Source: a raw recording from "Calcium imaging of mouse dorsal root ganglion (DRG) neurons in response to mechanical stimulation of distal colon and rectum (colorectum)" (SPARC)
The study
The authors image DRG from T12 to S1, ex vivo and still connected to the colorectum, in warm Krebs solution. They record neuronal responses to distension, mucosal shear and chemicals applied to the colorectum, and map where responding neurons lie.

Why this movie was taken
It is one of many recordings made to survey ganglia, stimuli and animals; nobody chose it for what it shows. It films the L5 DRG of a female mouse (29.9 weeks, saline group). The stimulus, inferred from the file name, is probably graded distension (15 to 60 mmHg steps); onset times are not recorded. VGLUT2 sensory neurons express GCaMP6f, brighter when calcium rises. Only a small share of a ganglion's neurons serve the colon. Top panel: widefield fluorescence, reduced in size. Bottom panel: same field, aligned, each spot's rise over baseline relative to its surroundings (black none, white 4%), lightly smoothed; it hides field-wide changes, and movement, focus shifts or debris can light it up. Rings or crescents during shifts are probably dust. 175 frames, one in 12 of 2100, so brief events can be missed. No time stamps (complete recordings last about 30 to 35 s); scale unknown.

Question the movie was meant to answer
Do any neurons in this ganglion change their calcium signal during the recording, and if so, where and when?

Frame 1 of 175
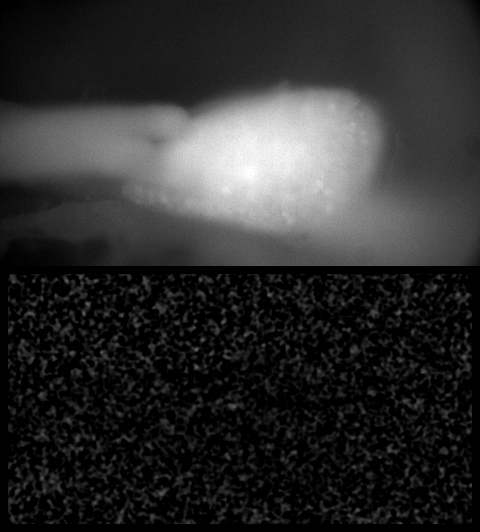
The L5 dorsal root ganglion holds the cell bodies of sensory neurons whose axons run out to the body and in to the spinal cord. Individual somata show as small round spots along its margins, while deeper cells blur into a bright core. The thick trunk joining one end is a bundle of their axons, either the root or the spinal nerve; the frame does not say which. VGLUT2 neurons, which include most nociceptors and many mechanosensory afferents, carry GCaMP6f here.

When the colorectum is stretched, mechanosensitive endings in its wall depolarise and fire. Spikes that travel along the axon and invade the soma open voltage-gated calcium channels, so GCaMP6f brightens in that cell body. In mice colonic afferents arise mainly from thoracolumbar and lumbosacral ganglia, with L5 usually contributing few, so the probable distension may recruit only scattered cells, or none.

At present no neuron stands out as active: the change map shows only fine speckle, equally strong off the ganglion. The brightest somata therefore reflect resting calcium, indicator level or depth, not firing. This is a single frame close to the baseline, so it cannot exclude steady ongoing activity.

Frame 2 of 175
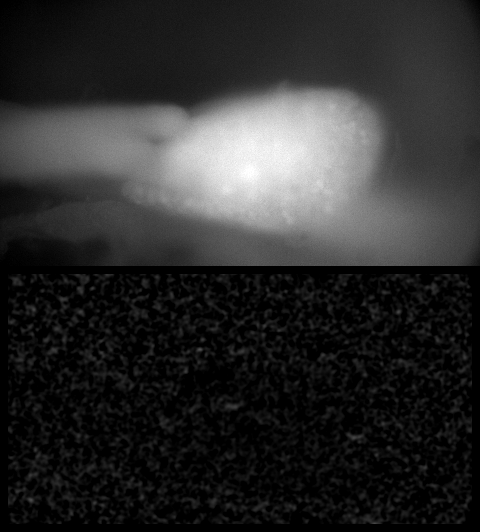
The sensory neurons stay quiet over this interval: no soma gains a compact, round rise in GCaMP6f that would report a burst of spikes invading the cell body. The change map still holds mostly fine speckle, no stronger over the ganglion than off it. Two faint smudges lie over the ganglion, one in its bright core and one, crescent-shaped, toward the end away from the trunk. Both are short arcs barely above the speckle, not filled discs the size of a soma. They are probably dust on the optics that shows up when the preparation sits slightly off its later position, so neither reports calcium entry. The somata themselves are as sharp as in the first frame, so focus has not changed.

The silence fits a period before the probable distension, or a stretch that recruits no visible L5 afferents; without an onset time the two cannot be separated. A brief transient between sampled frames could also have been missed.

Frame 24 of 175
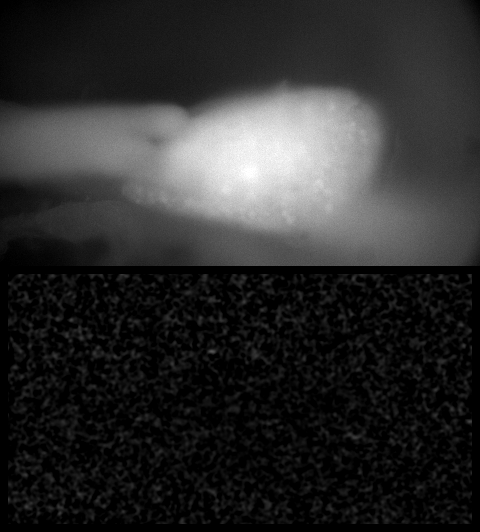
The sensory neurons remain at rest over this interval: no soma shows a compact GCaMP6f rise that builds and then decays. A burst of spikes invading a DRG soma usually leaves raised calcium for a good fraction of a second or longer, so sustained firing in a superficial neuron should have shown. A single spike, or activity in a deep, blurred cell, could still pass unseen.

The smudge in the bright core has gone. The crescent near the end away from the trunk comes and goes, most clearly around frame 20, without ever filling a cell outline, so it is probably dust on the optics and not a neuron. The somata keep the same sharpness, so focus loss is unlikely to hide a response. A small bright speck beside the upper border creeps steadily away from the trunk, by roughly one to two soma widths so far, and appears to lie just off the ganglion; a responding soma would stay put, so this is probably drifting debris.

Either the distension has not begun, or it has not visibly recruited L5 afferents.

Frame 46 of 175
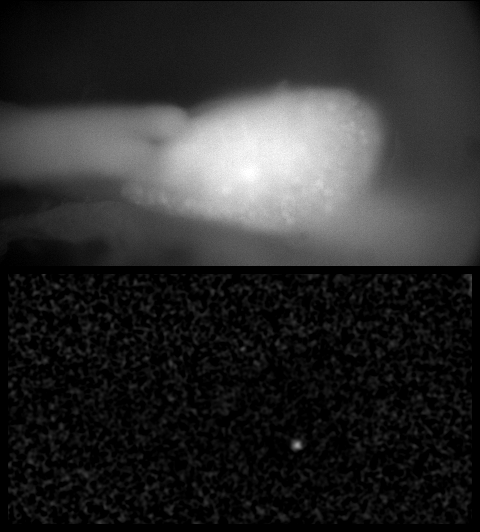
One sensory neuron has probably begun to fire intermittently. A compact, round GCaMP6f rise appears inside the ganglion, between the bright core and the somata near the end away from the trunk. It flickers up weakly around frame 35, is gone by frame 39, hints at a return at frame 42, and is clearly stronger now. It keeps the same place each time while its neighbours stay dark, so repeated spike bursts invading one soma explain it better than a focus shift or debris. Calcium apparently clears between bursts, as GCaMP6f's fast decay allows. The rise is only a few percent, probably diluted by out-of-focus glow; no distinct cell outline shows there in the raw image.

Whether this is distension-evoked or spontaneous firing cannot be told without an onset time, nor is the neuron's target known. The speck near the upper border keeps drifting steadily away from the trunk, which supports debris.

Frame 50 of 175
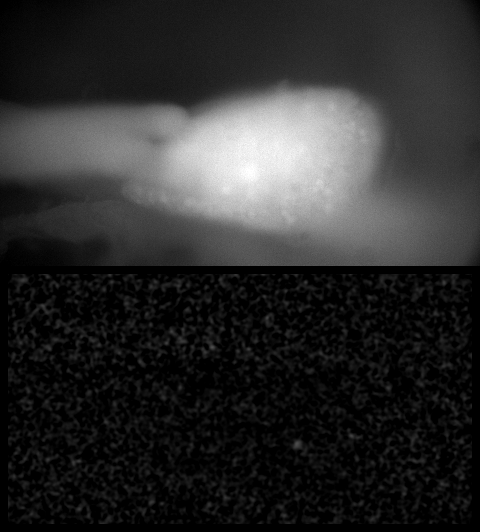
The active neuron slows its firing and is clearing calcium. Its GCaMP6f rise holds near its peak through frame 47, slips at frame 48, then falls to roughly two fifths of the peak by now, still clearly above baseline. If this recording lasts the usual 30 to 35 s, the fall takes roughly half a second, about what GCaMP6f allows after a short spike burst. As calcium channels close, pumps and exchangers in the plasma membrane, with uptake into the ER and mitochondria, probably draw calcium down, and the indicator releases its own.

The signal fades in place, keeping its compact shape. The preparation makes a slight shift at frame 49, about a tenth of a soma width, too small to explain the loss, so this decay strengthens the neuronal reading over drifting debris or a focus change. No other soma joins in. A single cell firing briefly could be a phasic response to a distension step or spontaneous discharge; firing that stayed brisk through a held stretch would have kept calcium near its peak.

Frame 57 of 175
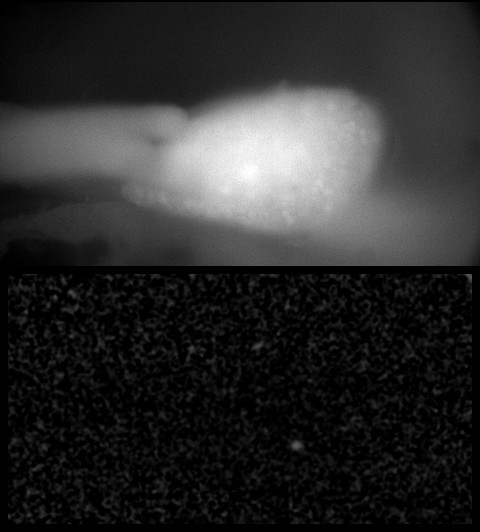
The same neuron fires again before its calcium has cleared. Its GCaMP6f signal climbs over frames 51 to 52, then stays raised through the current frame with a small dip at frames 54 to 55, in the same spot and with no other soma joining in. It reaches about two thirds of the earlier peak. If the recording lasts the usual 30 to 35 s, that plateau is about a second, longer than GCaMP6f's own decay after a short burst. Fresh spikes are therefore probably still invading the soma and opening calcium channels, so that entry roughly balances clearance. In related recordings from this type of preparation, single spikes stay separate up to about 4 Hz and fuse into a plateau by 8 Hz (PMC6513768), so several spikes a second would suffice.

This longer bout weakens the purely phasic reading. It suits irregular firing during a stretch, or spontaneous discharge in bursts; without an onset time neither is favoured.

The whole preparation shifts slightly between frames 54 and 57, but the rise came first and survives the shift, so movement did not create it. A faint smudge beside the upper border lies just off the tissue and continues the path of the earlier drifting speck, so it is probably debris.

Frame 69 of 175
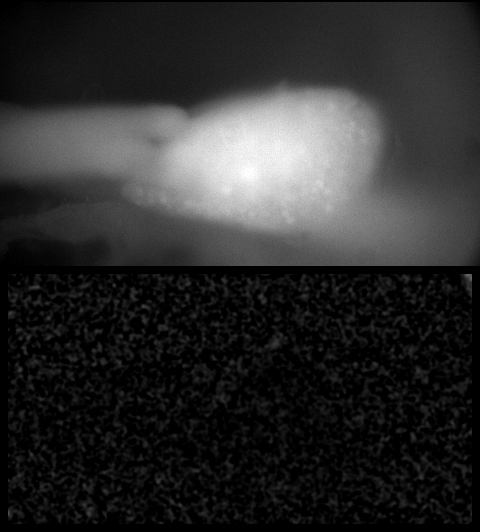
The active neuron has apparently ended its bout and returned to baseline. Its GCaMP6f rise sinks almost into the speckle at frame 59, returns weakly in the same spot at frames 61 to 62, fades again at frame 63, and is absent from about frame 64 on. If the recording lasts the usual 30 to 35 s, that is roughly one last short burst, then about a second without visible calcium entry, so clearance has probably overtaken influx as spikes stopped reaching the soma.

The loss and return each take under half a second, brisk but possible for GCaMP6f after only a few spikes. The somata differ too little in sharpness across this stretch for a focus change to produce the flicker or to hide a rise like the earlier ones.

No other soma responds. Irregular firing in one cell still fits either spontaneous discharge or a weak response to distension. The smudge off the upper border has moved farther from the trunk, again pointing to debris.

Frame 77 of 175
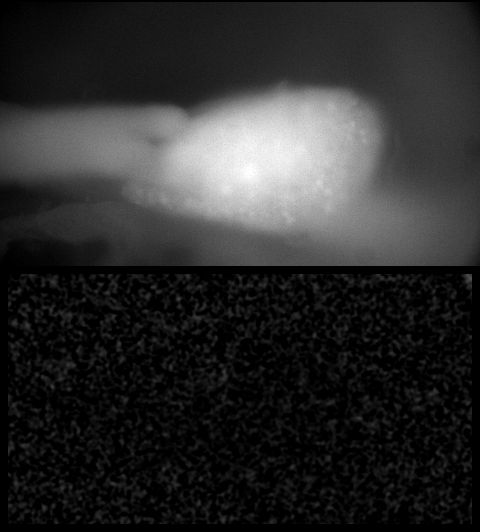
The L5 sensory neurons are quiet again, and the neuron that fired earlier stays silent. Its site shows no compact GCaMP6f rise in any sampled frame of this interval, and no other soma lights up. If the recording lasts the usual 30 to 35 s, this adds about a second and a half to the silence already seen. That is well beyond a brief gap between bursts, so the bout has probably ended and the cell has cleared its calcium to near resting level.

The somata at the margins keep similar sharpness, making a loss of focus a less likely reason for the silence, although single spikes or deep activity could still be missed. A faint, diffuse patch over the axon trunk in the current frame is barely above the speckle and has no history, so it is not evidence of axonal calcium entry.

The silence fits a lull in spontaneous bursting or an afferent that has adapted or lost its stimulus; the frames cannot choose between them.

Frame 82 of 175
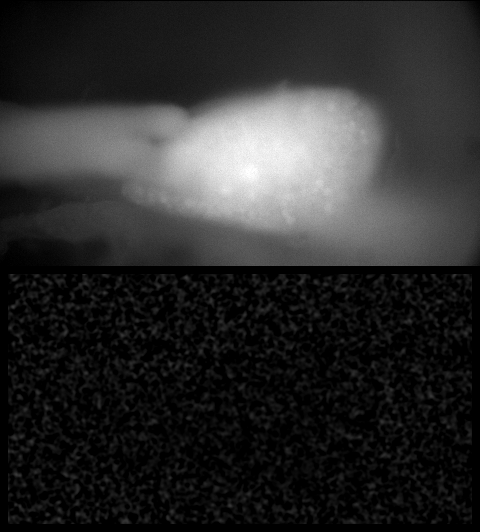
The L5 sensory neurons remain quiet, and the previously active cell shows no new calcium entry: no compact GCaMP6f rise appears at its site or in any other soma. If the recording lasts the usual 30 to 35 s, this adds about another second of silence, so that cell's bout looks finished for now rather than paused between closely spaced bursts. The somata at the margins keep their sharpness, so renewed firing like the earlier bout should have shown; single spikes or activity in deep, blurred cells could still be missed.

The faint marks around the trunk stay near the level of the speckle through frame 80 and never spread along the axons, so they are not evidence of axonal calcium. The whole preparation steps slightly in the current frame, by a small fraction of a soma width, and no neuron lights up with it.

The quiet still does not show whether a stimulus has ended, has not yet begun, or simply fails to recruit visible L5 afferents.

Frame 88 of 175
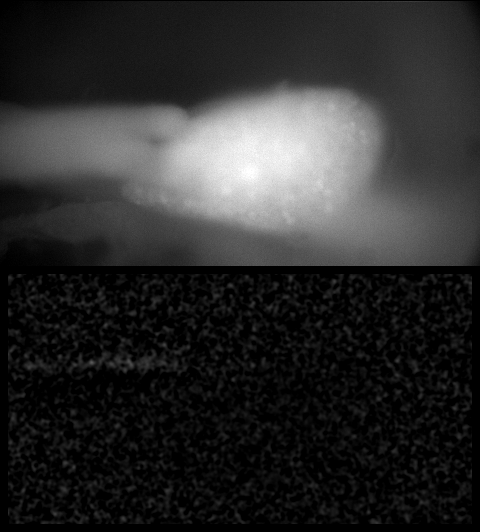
The L5 sensory neurons stay silent while something out of focus probably starts to drift past the axon trunk. A faint streak appears at the trunk's far end around frame 86, lengthens at frame 87, and by the current frame runs along most of the upper border toward the ganglion. Just inside it, the far part of the trunk dims by somewhat under one percent. The trunk's outline hardly moves as the streak advances, so a sideways nudge of the nerve explains the pattern poorly. Debris or mucus carried in the bath, shading the tissue and scattering its glow beyond the edge, fits better.

Axonal calcium entry is also a poor alternative. Action potentials would cross this length in milliseconds, not over several sampled frames, and firing axons should brighten the bundle, whereas here the bundle darkens.

The previously active cell shows no compact GCaMP6f rise, and no other soma joins. Nothing in this passing streak marks the start of distension.

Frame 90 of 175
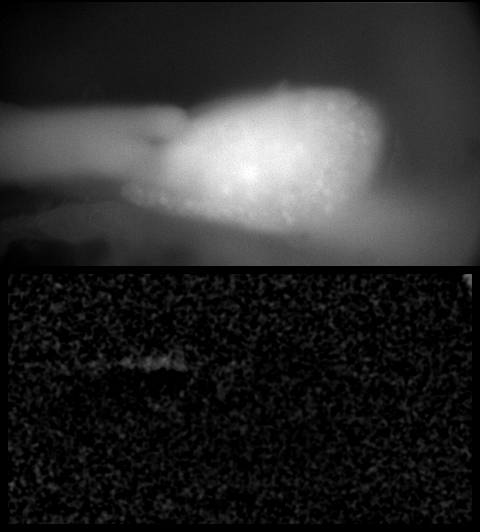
The L5 sensory neurons remain silent as the drifting disturbance moves along the axon trunk toward the ganglion. The streak on the trunk's upper border weakens at the far end and concentrates next to the ganglion, and the dimming inside the trunk has deepened to about one percent and followed it. A bright edge and a shaded interior that travel together suit an out-of-focus object passing over the tissue better than a bend of the nerve or calcium entry into axons.

The preparation also shifts slightly at frame 89, trunk and ganglion together and by less than a tenth of a soma width, and the bright patch at the field's far corner strengthens with it. That patch has already come and gone with earlier small drifts, so it reports movement of the whole preparation, separate from the travelling streak.

The previously active neuron and its neighbours show no compact GCaMP6f rise, and the somata keep their sharpness, so a response like the earlier one should not be hidden. Neither the streak nor the small shift marks distension.

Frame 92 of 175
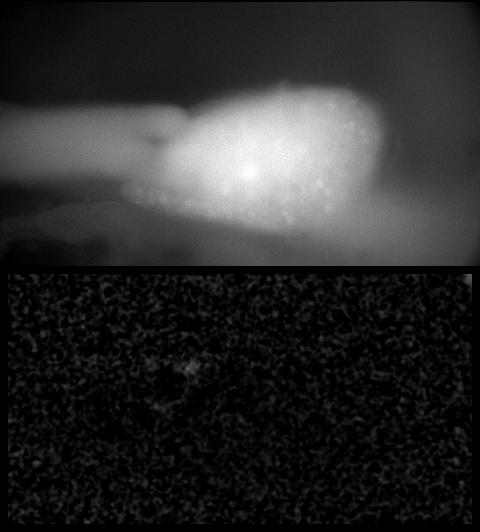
The L5 sensory neurons stay silent as the disturbance reaches the groove where trunk meets ganglion. The streak on the trunk's upper border shortens at frame 91, and by now only a small patch remains in that groove, with a dim area in the adjoining end of the trunk. The far trunk is recovering its brightness while the near end is still dimmed. Such an orderly passage from the far end toward the ganglion, over about a second if the recording lasts the usual 30 to 35 s, suits drifting debris and is far slower than action potentials.

The small shift of the whole preparation largely reverses at this frame, all along the trunk at once, which again separates it from the streak. The remaining patch is small enough to resemble a cell, but it is the last piece of the streak, with a dark area beside it, so it is not a good candidate for a firing soma.

Neither the previously active neuron nor any other shows a GCaMP6f rise, so neither the passing object nor the slight shift brought visible recruitment.

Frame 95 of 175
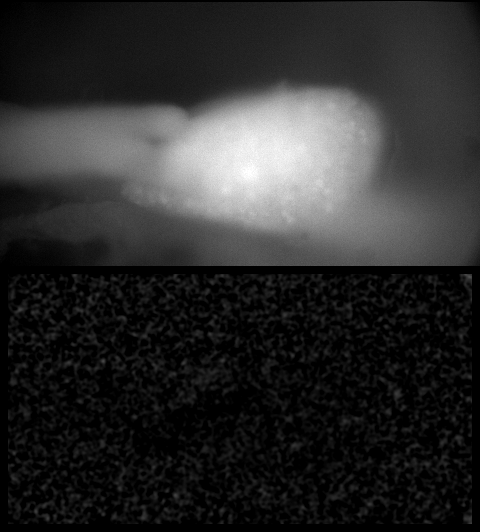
The L5 sensory neurons remain silent while the disturbance passes from the trunk onto the ganglion. The patch in the groove dims at frame 93 and is lost by frame 94. It leaves only a faint haze over the ganglion's adjoining shoulder, with a broad area just inside it dimmed by about half a percent. A soma clearing calcium should dim in place as a compact spot, as the active neuron did earlier. This patch instead loosens, spreads and moves on, which supports something drifting over the tissue more than calcium entry.

The off-tissue patch at the field's far corner has not disappeared, so the preparation as a whole has not quite regained its earlier position. The somata at the margins stay sharp. Neither the previously active neuron nor any other shows a compact rise that stands clear of the speckle. No visible firing has followed the passage so far, although single spikes or deep activity could be missed.

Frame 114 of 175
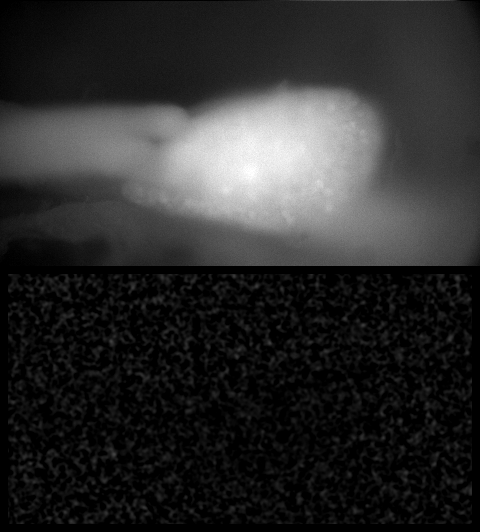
The L5 sensory neurons stay silent as the passing shade leaves the ganglion. The darker area moves a little deeper over the ganglion at frame 98 and has nearly gone by about frame 102. The haze on the shoulder thins but is still faintly traceable until about frame 110, and the off-tissue patch at the field's corner fades over the same stretch. No soma lights up as these signs fade, which supports a reversible optical disturbance by something in the bath over lasting calcium entry.

The previously active neuron shows no compact GCaMP6f rise in this stretch. If the recording lasts the usual 30 to 35 s, its silence now approaches ten seconds, against about five seconds of intermittent firing earlier. The margin somata keep their sharpness, so focus loss is unlikely to hide strong, sustained firing, though a brief burst could fall between frames.

The cell may be a rare spontaneous burster, or an afferent whose stimulus has ended or to which it has adapted. With only one episode and no onset time, the frames cannot decide.

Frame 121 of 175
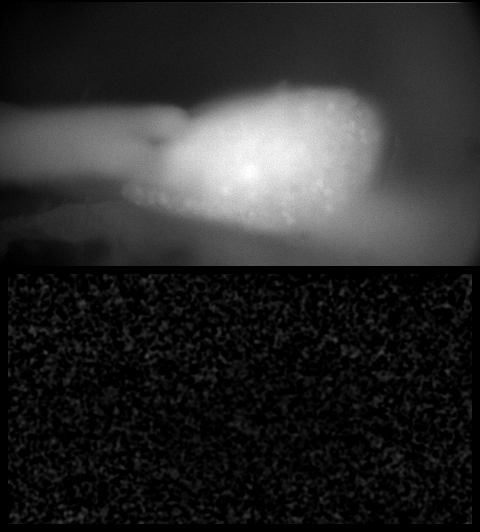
The L5 sensory neurons show no visible change. Neither the previously active cell nor any other soma gains a compact GCaMP6f rise that holds its place from one sampled frame to the next. If the recording lasts the usual 30 to 35 s, this adds a little over a second, taking that neuron's silence past ten seconds. Its earlier firing therefore looks like a single episode so far, not part of a rhythm that repeats every few seconds.

The whole preparation has probably drifted slightly, since the strip left at the field's upper edge by alignment has widened, but the somata are no softer. The change map stays flat through this, so the drift neither mimics firing nor accompanies visible recruitment. The remaining speckle is weakest over the bright ganglion, as photon noise would predict, so a rise like the earlier one should still be detectable there. Single spikes or deep, blurred activity could remain hidden.

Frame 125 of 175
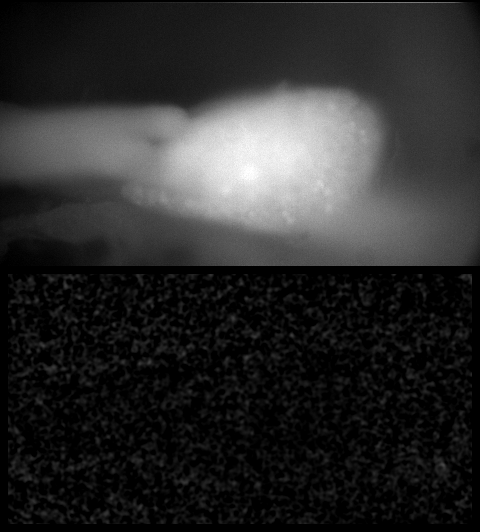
The L5 sensory neurons stay at rest: neither the previously active cell nor any other soma gains a compact GCaMP6f rise. If the recording lasts the usual 30 to 35 s, this adds only about 0.7 to 0.8 s of silence. It extends the lull without deciding between spontaneous discharge and a response to distension.

The trunk probably still sits slightly displaced with the rest of the preparation. By the last two frames a broken, very faint line lies along its upper border with a darker band just inside. Unlike the earlier streak, it does not travel, and the whole visible trunk is offset together by far less than a soma width. Small movement explains that better than calcium entry into axons.

A faint patch in the current frame lies in the blurred tissue beyond the ganglion, away from its somata, so it is not a candidate for a firing neuron here.

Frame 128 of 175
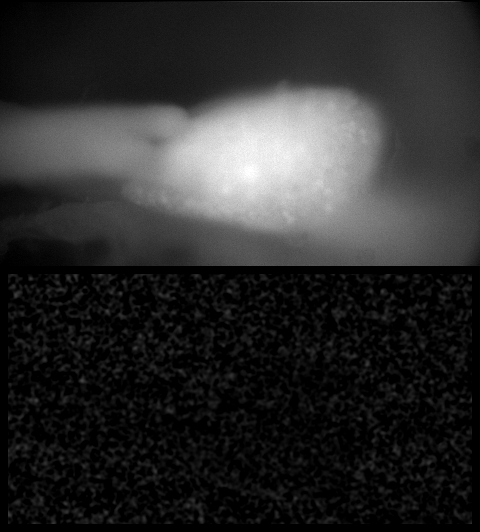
The L5 sensory neurons stay at rest, and the previously active cell still shows no compact GCaMP6f rise at its site. If the recording lasts the usual 30 to 35 s, this interval adds only about half a second of silence, too little to separate spontaneous discharge from a response to distension.

The trunk and ganglion step back together by frame 127, and the faint line along the trunk's upper border breaks up by frame 126 and is lost in the speckle by frame 127, so the small offset raised in the last note did not become an event. The patch in the blurred tissue beyond the ganglion also fades after frame 126, without a cell outline.

A very faint line lies near the ganglion's lower border in the current frame. The margin somata are as sharp as before, and the line follows the edge without resolving into cells. A slight tissue shift therefore explains it better than several neurons firing together, but it is barely above the speckle and has no history.

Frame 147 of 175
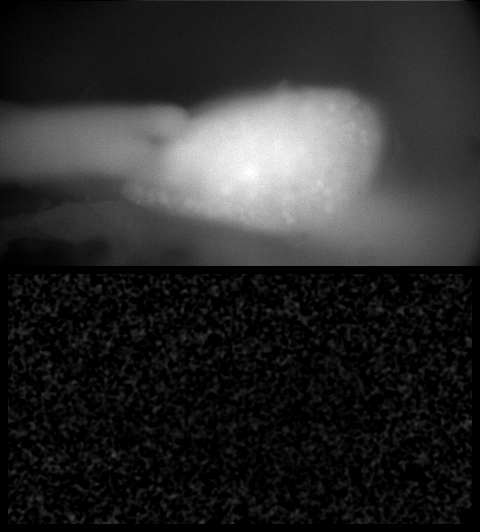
The L5 sensory neurons remain at rest, and the previously active cell shows no sustained, compact GCaMP6f rise. A flicker at its site around frames 139 to 140 is no larger than noise elsewhere and does not hold, so it is not convincing firing. If the recording lasts the usual 30 to 35 s, this interval adds over three seconds, bringing that neuron's visible silence to about 15 to 17 s. That is about three times as long as its whole firing episode, so the episode looks increasingly isolated. A slow spontaneous burster and an afferent that answered a past stimulus both remain possible, and a brief burst could fall between frames.

The very faint line near the ganglion's lower border has not persisted, as expected if a small tissue shift had caused it, while the somata keep the same sharpness. A faint haze in the groove between trunk and ganglion around frames 137 to 141 barely exceeds the speckle and is not sustained. It lies at the bright edge where earlier drifting material left its mark, so it is not a convincing soma response.

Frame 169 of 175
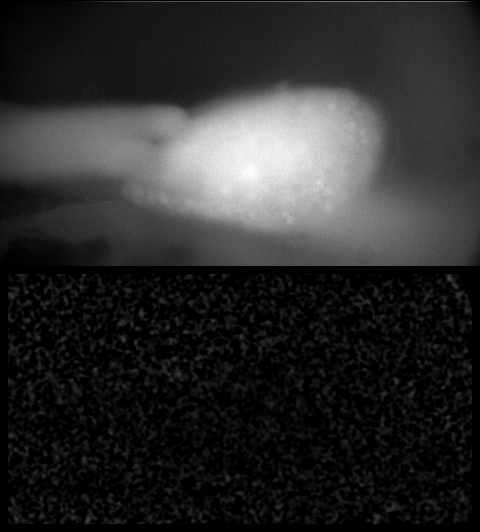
The L5 sensory neurons remain at rest almost to the end of the recording: neither the previously active cell nor any other soma gains a compact GCaMP6f rise in the frames checked. If the recording lasts the usual 30 to 35 s, this adds about four seconds, taking that neuron's visible silence to roughly 18 to 22 s, against about five seconds of intermittent firing. Calcium near its site stays at baseline, with no sign of a slow after-rise or a second episode. If distension steps were delivered during this stretch, they did not visibly recruit L5 cells, which would suit this ganglion's small colonic supply; without onset times, that remains a guess.

The whole preparation has probably drifted slightly again, since the off-tissue patch at the field's far corner faintly returns and the alignment strip at the upper edge is clearer. A weak haze near the trunk-ganglion groove barely exceeds the speckle and fits this movement better than firing.

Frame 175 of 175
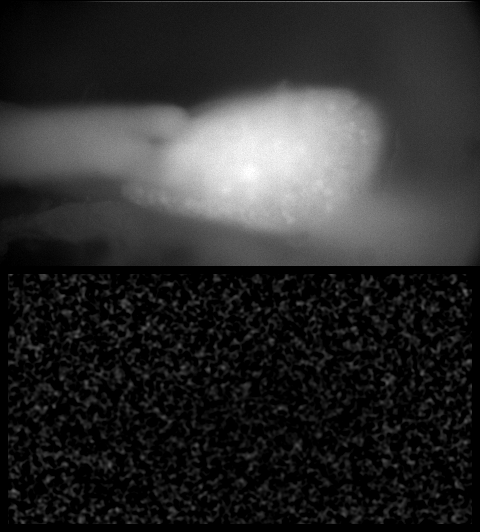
The L5 sensory neurons end the recording at rest: neither the previously active cell nor any other soma gains a compact GCaMP6f rise. The speckle strengthens in the last frame, but equally on and off the ganglion, so it reflects noise, probably from less averaging at the end of the recording, and not calcium entry. The haze near the trunk-ganglion groove and the off-tissue corner patch both sink back into the speckle, as expected of a small, reversible drift.

Over the whole movie, one neuron probably fired, intermittently from about frame 35 to 61, then stayed visibly silent for roughly 19 to 23 s if the recording lasts the usual 30 to 35 s. A single cell fits the sparse colonic supply of L5, but equally a spontaneous burster serving another tissue. Repeating the stimulus with a known onset would separate these; brief or deep activity could still have been missed.

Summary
The L5 ganglion houses sensory neurons that carry signals from body tissues to the spinal cord. When spikes invade a soma, calcium enters through voltage-gated channels and GCaMP6f brightens; pumps, exchangers and organelle uptake then probably clear it. Times below assume a 30 to 35 s recording.

No neuron stood out at first. From about frame 34 (6 to 7 s), one soma between the bright core and the end away from the trunk probably fired intermittently. Its calcium rose weakly, lapsed, returned briefly at frames 41 to 42, peaked at frames 46 to 47, fell to roughly two fifths of that by frame 50, then held a plateau from about frame 52 to 57. After a last weak return at frames 61 to 62 (10 to 12 s), it stayed visibly silent to the end. No neighbour joined in.

Around frames 86 to 95 (15 to 19 s) a bright edge with a faint shade beside it travelled along the trunk to the ganglion and then faded. It was probably something drifting in the bath. No visible firing accompanied it.

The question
Partly answered. One neuron probably changed its calcium, intermittently between frames 34 and 62, most clearly at frames 45 to 48 and 51 to 57. The compact rise returned to one fixed spot and decayed in place, and the slight shifts of the preparation were about a tenth of a soma width or less. Calcium entry therefore explains it better than movement or debris. The raw view shows no distinct cell outline there, so the identification is probable, not certain.

No other soma responded convincingly. Without onset times, the movie cannot show whether distension drove this cell or whether it serves the colon. In a related preparation only 7 of 791 colorectal afferents lay in L5, all high-threshold, and these answer each noxious pressure (PMC6513768). If rising steps continued here after frame 62, about 20 s of silence would fit such an afferent poorly. Brief or deep activity may have been missed.

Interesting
1. The neuron fired in separated bouts, with a plateau of about a second. This could mean irregular discharge during a stretch, spontaneous bursting, or discharge from an axon to another tissue that was cut in the dissection. I am fairly confident of the bouts, not of their cause. Repeat timed distensions, then block the colonic nerve with local lidocaine, which silences spontaneous firing that starts beyond the block (PMC11017743): firing that persists must arise in the ganglion or in other, cut axons.

2. The neuron fired without visible recruitment of neighbours. In other mouse studies, colonic inflammation increases gap-junction coupling among satellite glia and raises neuronal excitability (PMC4602093); in this saline-group animal coupling may be weak. Confidence is low, since one weakly active cell is a poor test. Stimulate single somata and compare control with inflamed animals, with and without a gap-junction blocker.

3. The travelling streak dimmed the trunk while its edge hardly moved, so passing debris or mucus is more likely than a tug from the colon or axonal calcium. A second recording of this ganglion shows a similar streak moving the same way. In a related preparation the bath already contained nifedipine (PMC6513768); if it did here too, strong colonic contraction is unlikely, and the soma's calcium probably entered mainly through channels other than L-type. Stop the bath flow: a drifting object should slow or stop, whereas a tug from the gut should continue.

